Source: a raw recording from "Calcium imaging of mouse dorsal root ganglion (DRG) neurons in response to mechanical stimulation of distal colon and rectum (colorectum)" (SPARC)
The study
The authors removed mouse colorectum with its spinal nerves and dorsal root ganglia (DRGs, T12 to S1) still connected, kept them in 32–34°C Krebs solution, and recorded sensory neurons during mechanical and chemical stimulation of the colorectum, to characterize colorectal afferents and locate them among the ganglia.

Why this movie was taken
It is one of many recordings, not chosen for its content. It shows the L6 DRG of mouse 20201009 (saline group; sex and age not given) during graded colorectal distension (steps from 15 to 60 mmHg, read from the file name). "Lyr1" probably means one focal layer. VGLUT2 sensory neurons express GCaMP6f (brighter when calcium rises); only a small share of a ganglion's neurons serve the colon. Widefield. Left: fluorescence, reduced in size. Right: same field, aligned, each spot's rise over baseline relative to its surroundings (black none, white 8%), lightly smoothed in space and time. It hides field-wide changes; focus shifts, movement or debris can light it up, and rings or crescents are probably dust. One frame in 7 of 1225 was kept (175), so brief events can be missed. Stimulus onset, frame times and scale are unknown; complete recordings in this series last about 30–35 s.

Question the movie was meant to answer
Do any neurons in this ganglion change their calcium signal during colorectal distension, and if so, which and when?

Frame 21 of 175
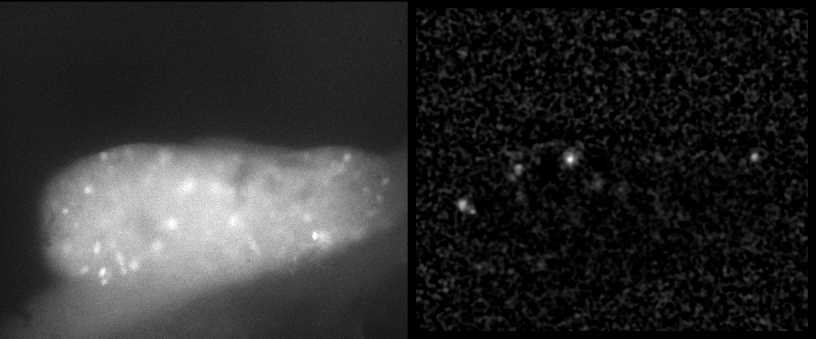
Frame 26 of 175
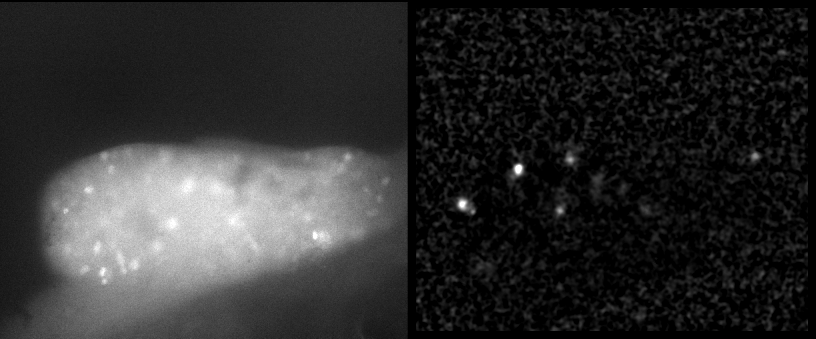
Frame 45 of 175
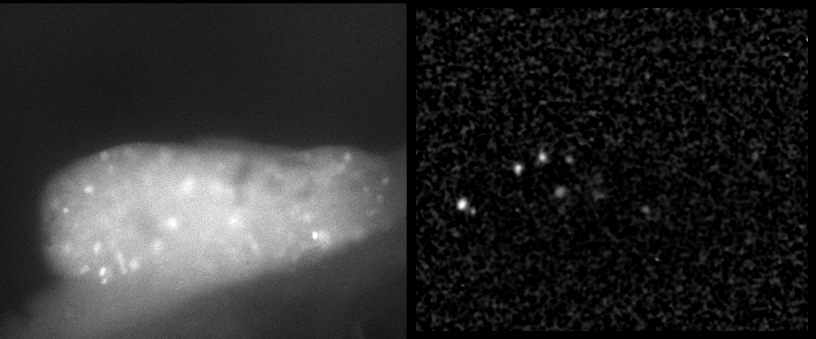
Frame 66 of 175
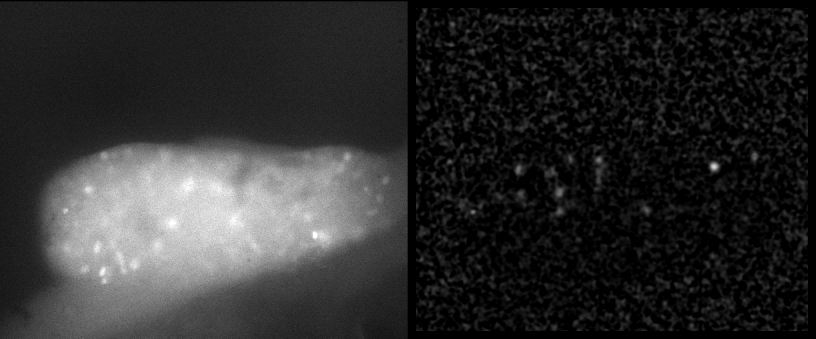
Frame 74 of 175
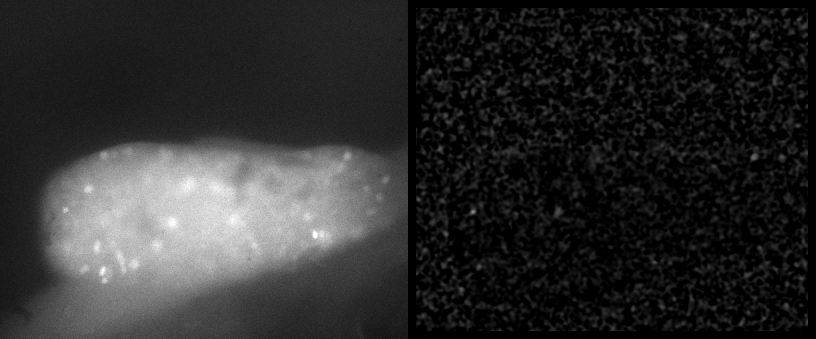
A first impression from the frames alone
The displacements may follow a regular clock of about 21–22 sampled frames. The notes put displacement starts near 20, 42, 85 and 106 and the main returns near 65 and 130. These fall close to a grid of 20, 42, 64, 85, 107 and 128, and the 43-frame gap is about two periods. Only the return at 98 is off the grid. Inference: a timed pressure protocol would produce this more readily than bath movement or spontaneous contraction, although a regular colonic rhythm could too. One grid slot (about 65–85) would then have no held displacement, so the sequence may not be a simple unbroken 15-30-45-60 mmHg staircase. If each slot is the 5 s step cited in the notes, 21.5 sampled frames (about 150 raw frames) implies about 30 frames/s and a recording of about 41 s, longer than the assumed 30–35 s. The grid was noticed after the fact and rests on six times known to within 1–5 frames.

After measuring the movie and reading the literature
Ganglion jolts follow a four-pulse stimulus clock
In all 5 distension movies examined, including this one, the ganglion's movement is best described by four pulses about 32 kept frames apart rather than a 21–22-frame beat, although in this recording two of the four jolts start about 12 frames late for an unknown reason.

The decisive test, a pressure or valve log, was not available, so the cause of the timing below is inferred.

When fluid distends the colorectum, the attached ganglion is tugged. The first reader noticed these tugs and proposed a clock of 21-22 sampled frames. The tugs are real, but that clock is not the best description.

The deposited images were already aligned, so tissue stays still while a black border records the movement removed. Specks fixed on the optics move with that border in 9 of 9 epochs. The ganglion moves at frames 19.4, 41.6, 85.4 and 105.7 and returns at 65.5, 97.6 and 130.4. Six of these fit a 21.5-frame grid; with the seventh, 98, the fit is no better than for random times.

I then fitted four pulses to the whole trace of each movie. The best period was 32-32.5 frames in 5 of 5 distension movies, from four mice. All four pulses are plain in Lyr2 and S1, about 24 frames on and 8 off; early pulses are weak in L5 and L2. The main movie favours 32.5 only modestly (R2 0.86 against 0.79), so the clock rests largely on the others. Still, 5 of its 7 edges fall within 1.5 frames of Lyr2's, including the 98 return that seemed off-grid. One shear movie showed drift without pulses.

The source paper describes programme-controlled valves giving four pressures in 5-s steps. If one pulse is 5 s, the recording lasts about 36 s at about 34 raw frames/s, which would largely remove the 41-s discrepancy. The "empty slot" at 65-85 is then a rest followed by a late start. The suspicion that this is not an unbroken staircase is supported where rests are visible.

What remains odd is that the first and third displacements start about 12 frames later than in Lyr2, and the first does not release near 32. Calcium supports a truly late third pulse: 10 of 14 regions rise at the actual onset, 1 of 14 in the nominal early window. For the first pulse the count is only 5 against 1 of 14. Near 32, three regions fall and five rise, so whether pressure dropped is unresolved. A sticking valve, a bubble or colonic tone are all possible and untested. These late starts cut two periods, 65 frames, nearly into thirds, which probably created the apparent beat.

The nearest known work is the source paper (PMC7991386), which corrects this movement as an artefact and, by caption, plots it in Fig. 3C. What is left is practical: in such recordings the border can show when the tissue moved, and pulses should not be assumed to have equal length.

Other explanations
1. A genuine 21.5-frame programme with one empty slot, used only in this file. For: six of seven times fit within about 2 frames. Against: the 98 return, best period 32.5 even in this movie, and 5 of 7 edges matching Lyr2. About 5%.
2. Spontaneous colonic rhythm as the clock. Against: equal 24-frame pulses and sharp edges in different mice, growing amplitude. About 3%; not directly testable here.
3. Bath or stage movement. Against: calcium changes accompany displacement, timing repeats across mice. Under 2%.
4. Alignment or display artefact. Against: fixed specks move with the border in 9 of 9 epochs. Under 1%.
5. Spliced or dropped frames causing the late rises. No identical neighbouring frames, and one inserted block would also delay later edges, which are on time. Under 5%, not excluded without raw timestamps.
Cause of the late rises: sticking valve, bubble, incomplete emptying, altered programme or colonic tone cannot be separated.

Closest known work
Nearest: PMC7991386 (opened, passages read): same rig, stepped distension, displacement plotted (Fig. 3C by caption). Differs: in the passages read, displacement is corrected as an artefact, not used to recover pulse times. PMC6513768 (opened, passages read): same lab, computer-controlled valves, same pressures and 5-s steps; differs in microscope, and I found no displacement timing in those passages. PMC6305597 (abstract only): motion correction in calcium imaging, only generally related. Left as new: only the file-specific timing and the two late starts in this recording, which is a technical note and not new biology.

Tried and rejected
Could not be run: comparison with a pressure or valve log, camera timestamps or all 1225 raw frames.
A first attempt to track dust locked onto tissue edges and was replaced by specks in the dark background. Frame-to-frame brightness in Lyr1 and Lyr2 does not correlate (maximum 0.17) and debris differs, so they were treated as separate recordings. Border measurement was too coarse for L2 and L5, so registration was added.
Against my reading: at the first rise only 5 of 14 ROIs increase; near 32, 3 fall and 5 rise, so a hidden pressure release there is not supported overall; the main movie itself favours 32.5 over 21.5 only modestly; in the shear movie the period scan picks 35, but there 21.5 and 32.5 fit equally (R2 0.97), because drift carries the fit.
Effect of processing: the black border is made by the authors' alignment, but fixed specks confirm the movement independently. Keeping one frame in 7 limits edge times to about one kept frame and cannot turn a 21.5-frame beat into 32.5, though it hides brief events. The right panel is smoothed in time and space and movement can light it up, so calcium onset times are approximate; the left-panel trace of one neuron also starts to rise at 19-20.

